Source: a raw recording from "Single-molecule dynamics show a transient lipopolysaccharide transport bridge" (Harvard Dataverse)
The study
The authors film single dye-labelled subunits (LptA, B, C, D or E) of the machine that carries lipopolysaccharide from the inner to the outer membrane of bacteria, inferred to be live Escherichia coli. Other recordings in the collection use induced LptC variants or LpxC inhibition.

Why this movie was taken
It is one of many routine recordings for tracking labelled subunits in untreated cells; nobody chose it for what it shows. Yellow to white is labelled LptC, the inner-membrane-anchored subunit (tag and dye unknown). Blue is cell bodies, from one inverted phase-contrast still taken about 30 s earlier and repeated in every frame, so it cannot show change and may be slightly offset. TIRF lights only the side of each cell next to the coverslip. There are 150 frames, 0.10 s apart, 0 to 15.2 s, the start of a 61 s recording. No stimulus is recorded. The view is a spot-rich 30.7 µm crop, 0.080 µm per pixel, lightly smoothed and background-subtracted, with fixed contrast and no bleach or drift correction; the brightest objects saturate. Spots may vanish by bleaching, blinking or leaving the lit zone; some may be dye on the glass.

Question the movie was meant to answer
Where are the LptC spots relative to the cells, and does each move, stay put, appear or disappear over time?

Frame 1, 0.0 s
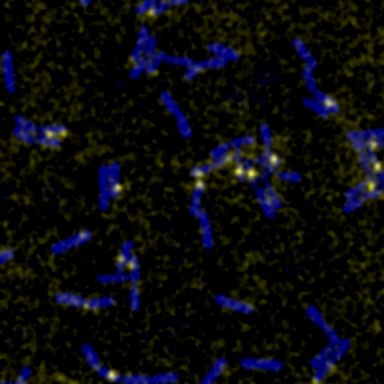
These rod-shaped cells, inferred to be *E. coli*, have to keep supplying lipopolysaccharide to their outer membrane. From other work, the LptB2FG ATPase pulls LPS out of the inner membrane and passes it to LptC, which is anchored there by a single helix. LptC hands it to LptA, whose periplasmic bridge leads to the LptD/E translocon in the outer membrane. An LptC outside a complete bridge should diffuse in the fluid inner membrane, whereas one coupled through LptA to LptD should be held nearly still, since outer-membrane proteins barely move. Tracking single LptC molecules can therefore probe how often the bridge is assembled, although confinement or other partners could also slow LptC.

At the start, the brightest LptC spots lie on or beside cells: a close pair and a third spot in the central cluster, three in the cluster at the field's edge, and singles along several other rods. Many cells, including isolated ones, show no clear spot, which probably reflects sparse labelling and the thin lit zone rather than missing LptC. Several spots sit near cell ends or contacts, but the earlier cell image may be offset, so polar placement is uncertain. Fainter haze within some cells could be fast-moving or out-of-focus LptC, or autofluorescence. One frame cannot separate bridged from free molecules.

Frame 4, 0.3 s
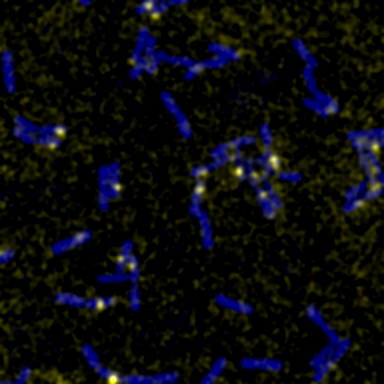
LptC already shows two kinds of behaviour within 0.3 s, as expected if some copies are tethered and others diffuse in the inner membrane. In the central cluster, one member of the close pair and the third bright spot hold position in every frame, as do the spots on the side-by-side cells and at the curved chain's bend. These could be LptC docked into bridges, but three intervals are too few to exclude confinement or dye on the glass.

Other LptC signals change from frame to frame. Along the gently curved cell, a spot appears about 1 µm farther on by 0.2 s, then stays; this is either fast diffusion or a second molecule. On an isolated rod, a spot brightens near one end, then dims and shifts inward. The other pair member fades while a spot strengthens in the adjoining cell, probably unrelated events. Bleaching, blinking or movement around the cell could explain such losses, so fading does not show bridge disassembly.

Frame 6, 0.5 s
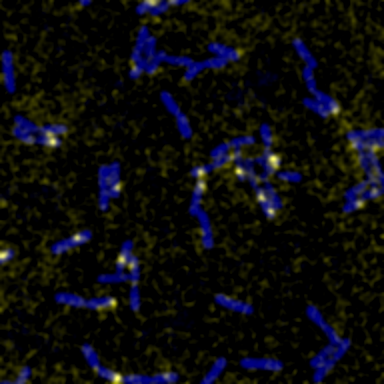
LptC keeps showing both mobile and slow behaviour, and one signal thought to have settled did not stay. On the gently curved cell, the paused signal is joined at 0.4 s by an equally bright one about 0.9 µm nearer the cell end; by 0.5 s the end peak dominates and the inner one is faint. The two peaks are separate, with a clear dip between them, so two LptC changing brightness in turn fits at least as well as one LptC diffusing in the inner membrane and lingering at both places during an exposure. Either way, the brief pause was weak evidence for a bridge.

In the central cluster, the brightest pair member and the third spot still hold position, consistent with tethering. The LptC at the curved chain's bend dims and shifts by about 0.3 µm, making firm anchoring less certain. On the joined cells at the opposite side of the field, one end spot disappears between 0.4 and 0.5 s while its neighbour persists; bleaching, blinking or departure could each explain it.

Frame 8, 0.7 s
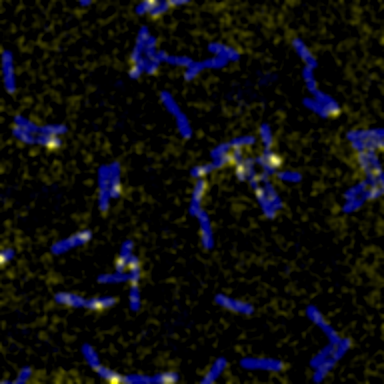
LptC on the gently curved cell reverses direction, or two molecules are taking turns. The end spot that dominated at 0.5 s shares the cell with a brighter spot about 1 µm inward at 0.6 s, and only the inner one remains at 0.7 s. Two separate peaks in the same exposure again favour two LptC over one fast molecule shuttling between the sites. On the isolated rod, LptC stays within about 0.3 µm to 0.6 s, then dims and shifts roughly 0.4 µm toward the end, consistent with slow diffusion along the membrane.

The brightest LptC in the central cluster and the one at the curved chain's bend stay nearly in place, so tethering remains possible for both, although the bend spot is partly cut off by the edge of the view. On the cluster's side-by-side cells, the LptC at the outer end fades and is gone by 0.7 s, so its end is ambiguous: bleaching, blinking or departure could remove it, with or without bridge disassembly.

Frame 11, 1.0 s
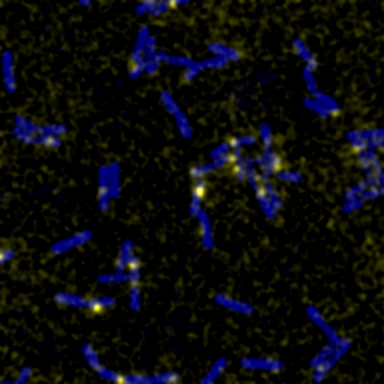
The LptC molecules that looked best tethered now move or weaken, so holding still for under a second is poor evidence of a bridge. In the central cluster, the brightest signal becomes two nearly equal peaks about 0.7 µm apart at 0.8 s, then dims to one, which by 1.0 s lies near the newer position; two LptC, one bleaching or blinking, would fit, as would a displacement. LptC at the curved chain's bend creeps about 0.5 µm along the chain while other spots stay put, so stage drift is unlikely. This suggests slow membrane diffusion and weakens my earlier tethering reading.

On the chain beside the cluster, LptC signal changes from a streak along the cell to a compact, bright spot by 1.0 s. A diffusing molecule that slows concentrates its light this way, perhaps through docking, but the arrival of a second LptC is equally possible. LptC on the gently curved cell pauses again. The isolated rod's LptC brightens near the end at 0.8 s and is lost by 1.0 s, with no clear cause.

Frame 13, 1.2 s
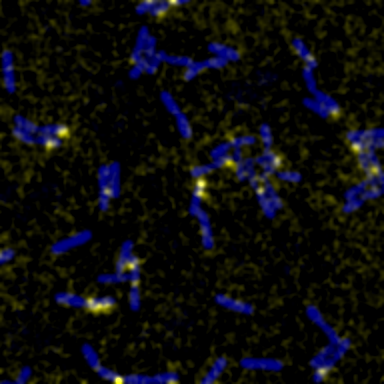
LptC on the chain beside the cluster now looks like two molecules rather than one that has slowed. The compact signal lengthens at 1.1 s and resolves into two peaks about 0.7 µm apart by 1.2 s. Two LptC that overlapped and then separated would fit, as would one diffusing molecule caught at two places during an exposure. Either weakens my suggestion that the compact spot at 1.0 s meant docking.

LptC on the gently curved cell ends its latest pause, spreading from a spot into a streak of roughly 2 µm. Diffusion of one or more molecules in the inner membrane probably explains this, again without stable tethering. On the joined cells, a bright LptC appears at one cell end at 1.2 s while its neighbour holds position; dye recovery or movement into the lit zone could produce it, so this is not evidence of bridge assembly. LptC at the curved chain's bend barely shifts, so its earlier creep has slowed, consistent with confinement or temporary binding.

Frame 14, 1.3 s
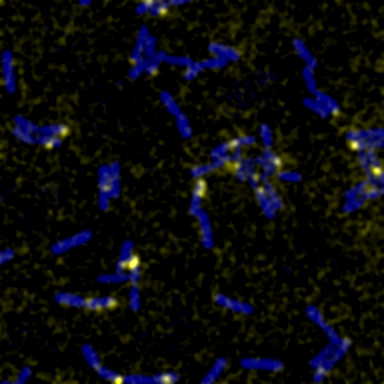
LptC on the gently curved cell breaks up from a continuous streak into a distinct spot near the cell end and a weaker patch about 1.5 µm inward. Signal at both places fits at least two molecules diffusing in the inner membrane, although one fast LptC smeared over the exposure is still possible.

In the small branched group, LptC signal sharpens and brightens strongly beside a dimmer neighbour, while a spot about 1.6 µm away at a cell junction disappears. That distance is long for a membrane protein in 0.1 s and may cross between cells, so transfer is unlikely. A second dye switching on, or LptC slowing so that its light concentrates, better explains the gain.

On the chain beside the cluster, the two peaks dim and become more equal but remain about 0.7 µm apart with a dip between them, so the same two positions are now occupied in successive exposures and two molecules remain the better reading. LptC at the curved chain's bend and the joined cells' pair hold position, still compatible with tethering.

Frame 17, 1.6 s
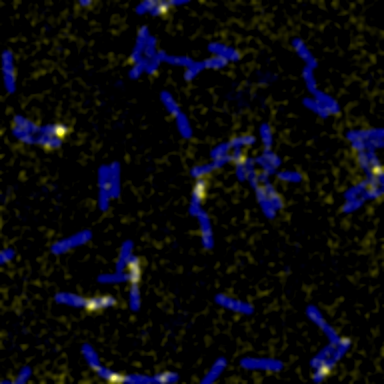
LptC still switches between compact and extended signals, but some of the change is probably second copies becoming visible. In the small branched group, the signal that sharpened at 1.3 s stays compact to 1.5 s; by 1.6 s it reaches more than 1 µm toward the junction, with one peak still at the original site and another about 1.2 µm away. A second LptC lighting up while the first holds fits the two peaks well, though one LptC diffusing in the inner membrane during the exposure would look similar. LptC at the curved chain's bend spreads lengthwise and shifts about 0.3 µm, weakening last note's tethering reading again.

Other copies vanish without first moving. One LptC on the central cluster's arched side arm and one in the cluster at the field's edge hold position to 1.5 s and are gone at 1.6 s. Such abrupt loss favours bleaching or blinking, and leaves their bridge status unknown. A nearby edge-cluster LptC persists, dimmer. On the joined cells, the end spot strengthens while its neighbour fades, more likely independent dye or depth changes than exchange between sites.

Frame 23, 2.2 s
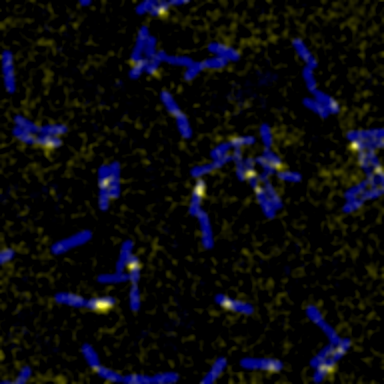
LptC settles at some sites and spreads or disappears at others, so intermittent confinement still fits better than permanent tethering. In the small branched group, signal withdraws from the junction and is compact again by 1.9 s at the site where the spot sat before it stretched, within about 0.2 µm; it holds there to 2.2 s, though dimming. A held LptC that a second copy briefly joined would do this, as would recapture at one site. On the chain beside the cluster, LptC stays within a few tenths of a micron throughout, now the longest hold on that chain.

On the gently curved cell, LptC creeps about 0.4 µm toward the end, shows two peaks about 1 µm apart at 2.1 s, then merges into one brighter signal. Two molecules meeting would explain the gain.

The bend LptC shifts inward, dims at 2.0 s and disappears, leaving its bridge status unknown. In the edge cluster, a corner spot relights by 2.1 s within about 0.1 µm of where one was lost at 1.6 s, and its neighbour also fades and returns. Losses therefore need not be permanent bleaching; blinking, depth changes or arrivals all fit.

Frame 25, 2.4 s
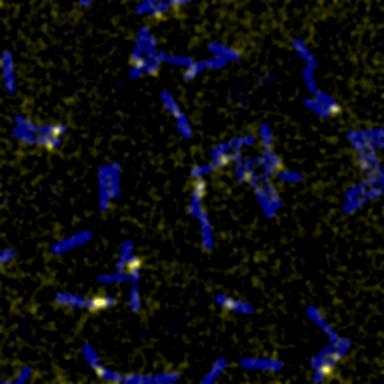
LptC at several sites stays local while changing brightness, so one dim frame is poor evidence that a molecule has left or a bridge has come apart. In the small branched group, LptC brightens again within a few tenths of a micron of its earlier site, so the dimming to 2.2 s was not permanent loss. On the curved chain, signal reappears 0.5-0.7 µm farther along from where the bend LptC was last seen; the same molecule moving on or a new arrival would fit.

On the gently curved cell, the bright LptC signal shifts only about 0.3 µm inward, fitting slow diffusion or brief confinement. On the chain beside the cluster, LptC stays local but dims and broadens, which still allows tethering.

In the edge cluster, the corner LptC gives way to a weak, spread signal at 2.3 s and is gone by 2.4 s. Release followed by fast diffusion is possible, but so are dye blinking and depth change. On the joined cells, a second spot appears beside a persistent one, probably a separate LptC becoming visible.

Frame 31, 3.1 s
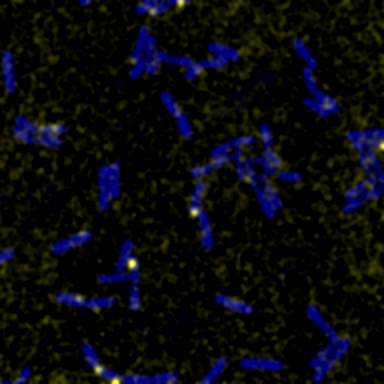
LptC now gives its clearest case of sustained holding, beside others that keep roaming. In the small branched group, the elongated signal contracts to a bright, compact spot by 2.7 s and barely moves through 3.1 s. An LptC docked into a bridge would look like this, but so would confinement, dye on the glass, or one molecule remaining after an overlapping one went dark.

On the chain beside the cluster, a second LptC becomes visible near a cell junction at 2.6 s, about 2 µm from the first, and holds in place to 3.1 s. The first shifts by roughly half a micron between 2.7 and 3.0 s and is gone at 3.1 s. They are visible together, so they are separate molecules; the first one's displacement before its loss makes slow diffusion more likely than firm anchoring, without explaining its disappearance.

On the gently curved cell, LptC splits into two peaks by 2.8 s, largely rejoins at 2.9 s, then almost vanishes at 3.0 s, again favouring two mobile molecules. On the side-by-side rods, a spot brightens until 2.8 s, then spreads and fades, fitting a short pause followed by diffusion.

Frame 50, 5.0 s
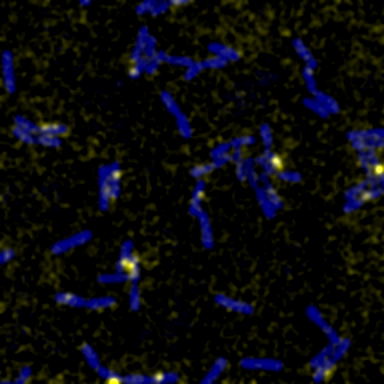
LptC shows its longest holds so far alongside mobile copies. In the small branched group, the compact LptC stays bright to 3.9 s, then dims, and from 4.4 s a second signal appears 0.7-1 µm away. The original site remains lit through 5.0 s, so the hold has not ended; a newcomer has joined it. Bridge docking could keep LptC there, as could confinement or replacement of one copy by another.

On the gently curved cell, two bright LptC spots about 2 µm apart are visible together from 3.3 to 3.7 s, one in each half, which establishes at least two copies there. On the chain beside the cluster, the junction LptC holds for about 1.5 s, to 4.0 s, then fades; signal later appears along the adjoining cell, through release or a separate arrival.

Near the curved chain's bend, LptC creeps roughly 0.8 µm along the chain toward a bright neighbour by 4.1 s and is no longer separate at 4.3 s. The neighbour stays nearly fixed at the edge of the view, so drift cannot explain the creep. In the central cluster, LptC appears near the crossing at 3.4 s, disappears, and returns at the same place by 4.6 s, fitting blinking or repeat visits.

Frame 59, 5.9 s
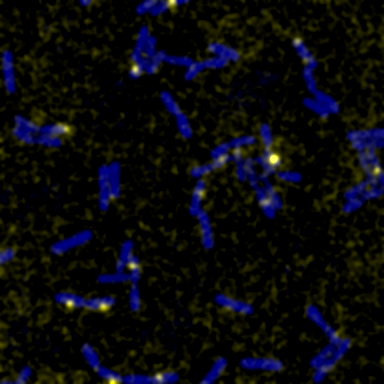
LptC keeps alternating between roaming and local holding, and the gently curved cell again shows more than one molecule. One spot there is joined by a second at 5.5 s, about 1.7 µm away. The second is nearly dark at 5.8 s, and at 5.9 s a spot lies about 2.7 µm from the first. One LptC therefore stays fairly local while another diffuses outward, although the later spot could be a third copy.

In the central cluster, the signal beside the crossing stays lit throughout; it dims at 5.3-5.5 s, brightens from 5.6 s and is compact by 5.9 s, shifted about 0.5 µm. Slowing by docking would concentrate light this way, but so would two overlapping molecules or dye recovery. In the small branched group, the weaker LptC peak is lost by 5.3 s, while the original site dims but remains lit, favouring bleaching or blinking of the newcomer.

Two LptC spots on the curved chain barely move throughout, so tethering remains plausible, as does dye on the glass.

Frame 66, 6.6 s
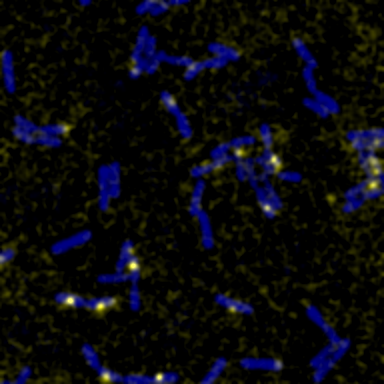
The LptC that condensed in the central cluster stays compact and bright through 6.4 s, then gains a dimmer lobe about 0.7 µm away by 6.6 s while its main peak weakens in place. A second LptC alongside would fit; partial release into membrane diffusion is also possible. In the cluster's lower arm, a weaker LptC shifts about 0.4 µm toward the cell end, by slow diffusion or within a confined zone.

In the edge cluster, a second LptC becomes visible at 6.4 s, and signal spreads over several peaks by 6.6 s, so at least two copies are present. On the gently curved cell, one LptC holds while the other fades at 6.0-6.1 s and condenses again by 6.5 s.

On the curved chain, the LptC near the bend shifts about 0.5 µm while its companion stays fixed, so my claim that both looked tethered now applies only to the companion. The small branched group's LptC also holds throughout. An isolated rod that was briefly lit at 3.0 and 4.0-4.6 s gains LptC signal again from about 6.2 s, so a rod without a spot does not lack LptC.

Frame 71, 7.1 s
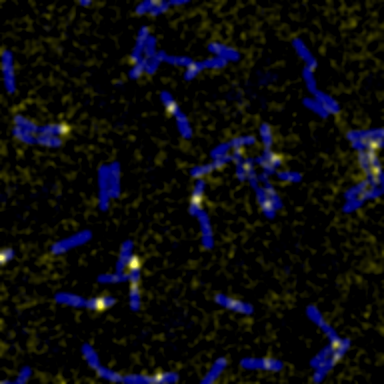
LptC again ends some holds and starts others. In the central cluster, the signal that gained a lobe at 6.6 s is compact again at nearly the same site from 6.7 to 7.0 s, then spreads and dims at 7.1 s. Loss of the lobe while the main spot stayed put fits an overlapping second molecule better than release of the held one, although rapid rebinding is possible.

On the gently curved cell, one LptC disappears between 6.8 and 6.9 s without first moving, while its partner holds, favouring bleaching or blinking. The curved chain's bend LptC also fades away, but its companion still stays put.

On a short isolated rod, a compact LptC spreads lengthwise by 6.9 s and dims, as expected if a brief pause gives way to diffusion. Meanwhile LptC becomes visible on the chain beside the cluster and at the V-shaped group's junction, staying local for 0.2-0.4 s. Docking could hold these newcomers, but their arrivals are too recent to tell.

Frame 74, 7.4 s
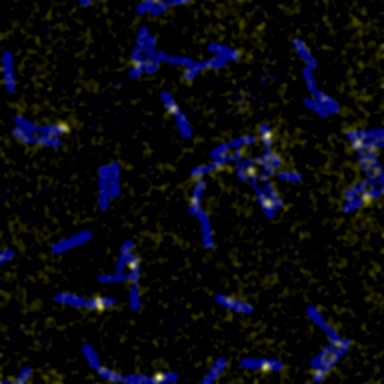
LptC in the V-shaped group leaves the junction quickly, so the docking I allowed at 7.1 s was at most brief. Its signal shifts about 1 µm along the neighbouring cell by 7.2 s, then spreads toward that cell's far end and persists there weakly at 7.4 s. Inner-membrane diffusion fits the first shift, but roughly 2 µm more in 0.1 s is very fast, so a second LptC probably contributes.

In the central cluster, LptC near the crossing holds to 7.3 s and vanishes at 7.4 s as the upper-arm signal sharpens. That weaker signal was already visible alongside it, so separate molecules fit better than a 2 µm jump. The lower-arm LptC stays put, consistent with tethering or confinement.

In the edge cluster, mid-arm signals disperse and fade while LptC becomes visible on the lower arm by 7.3 s. The curved chain's companion and the small branched group's LptC still hold; the latter dims in place, suggesting dye loss rather than release.

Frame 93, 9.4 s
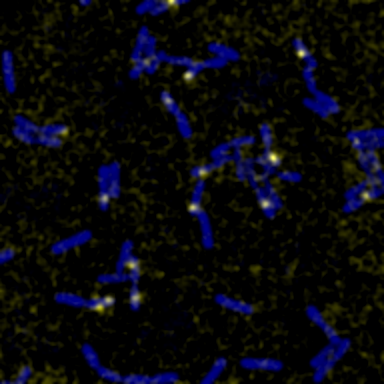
LptC's long-lived stationary spots now split: some are lost and one persists. The curved chain's companion LptC stays in place to 7.9 s and is gone by 8.0 s, ending a hold of about 3.3 s. On the joined cells, LptC near one cell end, fixed within a few tenths of a micron since 5.6 s, lasts to 8.5 s, about 2.9 s. Loss without much movement favours bleaching or blinking, so neither reveals whether a bridge came apart. In the small branched group, the held LptC brightens again by 7.8-8.1 s, so my suggestion of dye loss was premature, and a separate LptC becomes visible on the group's lower cell.

In the central cluster, signal returns near the crossing by 7.8 s while the upper-arm spot is still visible at 8.1 s, supporting separate molecules. After shifting briefly, the crossing LptC stays local from 8.2 to 9.4 s, as tethering or confinement would allow. The lower-arm LptC spreads and disappears, then reappears nearby at 9.4 s, through blinking, return or a new arrival.

On the thin chain beyond this cluster, LptC appears by 8.2 s and creeps roughly 0.5 µm inward, more like slow diffusion than firm anchoring.

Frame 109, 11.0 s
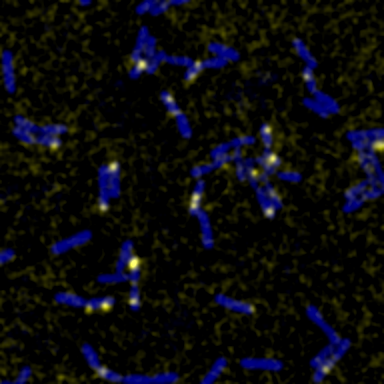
Two LptC signals stay local while others move or vanish, so a few long-held copies still coexist with a mobile pool. At the central cluster's crossing, LptC brightens through 9.9 s, then dims in place but persists, extending its local signal to about 3 s. The small branched group's LptC also stays within a few tenths of a micron and sharpens by 10.2 s. Bridge docking would fit both; so would confinement, or dye replaced by new arrivals at the same site.

On the thin chain, LptC holds until 9.9 s, so my slow-diffusion reading missed a pause. It is gone at 10.2 s, and signal appears about 2 µm along the chain by 10.7 s. Release and diffusion could cover that distance, but so could a second molecule.

On the cluster's side arm, LptC condenses at 10.5 s, splits into two peaks about 1.3 µm apart, then is nearly lost by 11.0 s, probably a brief pause of one or two mobile copies. The lower-arm LptC shifts to the cell end with gaps, so tethering there looks less likely.

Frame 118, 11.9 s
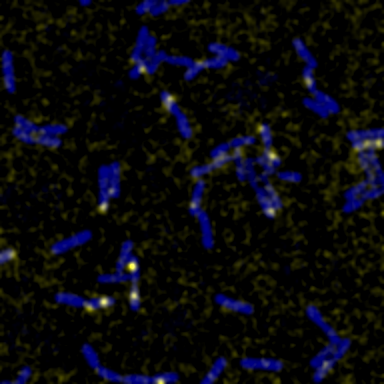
LptC at the central cluster's crossing keeps holding, now for about 4 s, while nearby copies come and go, so tethering or repeated capture at that site remains plausible. It dims in place rather than wandering. On the side arm, another LptC becomes compact at 11.4-11.6 s, then smears along the cell by 11.9 s, fitting a pause of a few tenths of a second followed by diffusion. The upper-arm LptC holds to 11.3 s, disappears, and signal returns near that tip at 11.9 s, through blinking, return or a new arrival.

In the small branched group, LptC stretches and dims by 11.3 s, then condenses again within a few tenths of a micron by 11.9 s. Brief rebinding could do this, as could overlapping molecules.

On the side-by-side rods, LptC at one end stays put while the opposite-end signal is lost by 11.6 s. In the edge cluster, one bright signal gives way to several peaks by 11.9 s, probably from more than one copy.

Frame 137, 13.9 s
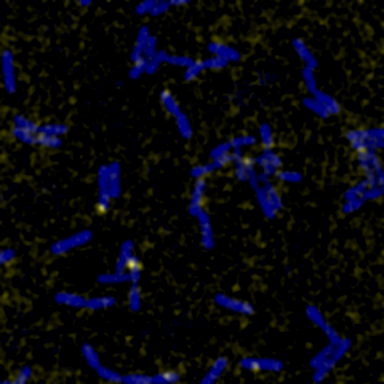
LptC's longest hold in the central cluster ends as it and a neighbour close the gap between them. The copy at the crossing, local for about 4 s, dims at 12.1-12.2 s; at 12.5 s it, or a successor, is visible about 0.6 µm away toward the upper arm, while the upper-arm copy has moved about 0.5 µm inward from its tip. Both are visible together at 12.5-12.6 s as their separation falls from about 1.2 to 0.8 µm. One elongated signal lies between their old positions at 12.9 s and nearly vanishes by 13.3 s. Displacement before loss suits undocking or release from confinement better than bleaching in place, but new arrivals could also do this.

In the small branched group, the main LptC site stays occupied within a few tenths of a micron despite repeated dimming; its neighbour fades in place by 13.6 s. On the side-by-side rods, a spot on the adjoining rod is visible from 12.3 s, before the end spot is lost at 12.5 s, so they are separate molecules. The end site is lit again by 12.8 s and stays so to 13.9 s, through tethering, confinement or repeated capture.

Elsewhere LptC stays mobile: in the rods at the field's opposite edge, a compact spot shifts about 1 µm by 13.6 s, then spreads and fades, as expected for inner-membrane diffusion.

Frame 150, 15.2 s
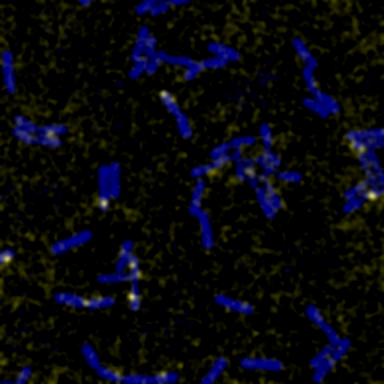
LptC ends this recording still divided between mobile copies and sites that stay occupied for a second or more, but far fewer copies are visible than at the start, probably because dyes have bleached. On the gently curved cell, two signals at 14.1 s give way to one very bright, compact spot near mid-cell, which lasts through 14.5 s and then spreads and fades. Two diffusing LptC overlapping briefly would fit that gain better than one slowing; docking is possible but short.

In the small branched group, the main site stretches into two peaks by 14.5 s. It is still lit when signal appears on the lower cell at 15.0 s, so that newcomer is probably a separate molecule.

LptC at the end of the side-by-side rods stays within about 0.5 µm throughout, as tethering or confinement would allow. In the central cluster, LptC creeps about 0.8 µm, more like slow diffusion than firm anchoring. Holding alone still cannot identify bridged LptC.

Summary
From other work, LptB2FG extracts lipopolysaccharide from the inner membrane and passes it to LptC, whose helix sits at the LptF/G gate [PMC6744409]; LptC hands it to the LptA bridge leading to LptD/E. Unbridged LptC should diffuse in the inner membrane, while bridged LptC should be nearly still, as TolA is when colicin couples it to outer-membrane proteins [PMC5852019]. Here, LptC showed both behaviours. Visible spots fell from about 20 to 9 per frame over 15 s, as bleaching would cause.

On the gently curved cell, LptC roamed from the first second, and two separate copies were clear by 3.3-3.7 s. Several sites held for about 3-4 s: the curved chain's companion (4.6-7.9 s), a joined-cell end (5.6-8.5 s) and the central crossing (about 8.2-12.2 s). The small branched group's main site stayed lit in all 150 frames, so newcomers there came and went beside a persistent signal. Some holds ended in displacement, others in abrupt loss. No frame shows bridge assembly or disassembly directly.

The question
Partly answered. Essentially all LptC spots lie on or beside cells, although cells cover only about a tenth of the view: only 1 of 1,792 detections lay about 1 µm or more from any cell, so dye on the glass is unlikely to explain most still spots. The cell image is offset by about 0.2 µm at most, and no stage drift was found. Most LptC moves or vanishes within a second: leaving out the always-lit site, a spot is found within 0.24 µm of the same place 1 s later in 15% of cases, against about 2% by chance. The same measure on cells gives 46% in another LptC recording, 64% for LptA and 87% for LptE, so LptC here is the least persistent, though bleaching and labelling may differ. Bleaching, blinking, depth changes and crossing molecules prevent most appearances and losses from being assigned a cause, and stillness does not prove bridging.

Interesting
1. One LptC site in the small branched group never goes dark and fluctuates strongly within about 0.1 µm for most of the recording, while other holds last 4 s or less. Repeated capture at a persistent bridge or LptD site, several copies, or an unusually stable aggregate would fit. Long-term recurrence elsewhere is weak (3% after 10 s, 1.5% by chance). Confidence: persistence high, cause low. Test: co-image LptD and count bleaching steps at this site.

2. LptC signal alternates between compact and smeared, with holds from tenths of a second to about 4 s. This could reflect reversible docking, although many changes look like second copies appearing beside a held one. Confidence: moderate for switching, low for docking. Test: faster imaging with hidden-state tracking, LptA-binding mutants and fixed-cell bleaching controls.

3. Some apparent steps reach 1-2 µm in 0.1 s. Even 1 µm implies roughly 2.5 µm²/s, against 0.4 µm²/s or less for a single-helix inner-membrane protein [PMC4276291], though TonB moves faster within small zones [PMC5147803]. Separate molecules are likeliest; a cleaved tag or free dye is possible. Confidence: low. Test: sparser labelling, millisecond exposures, an in-gel cleavage check and untagged, dye-treated cells.

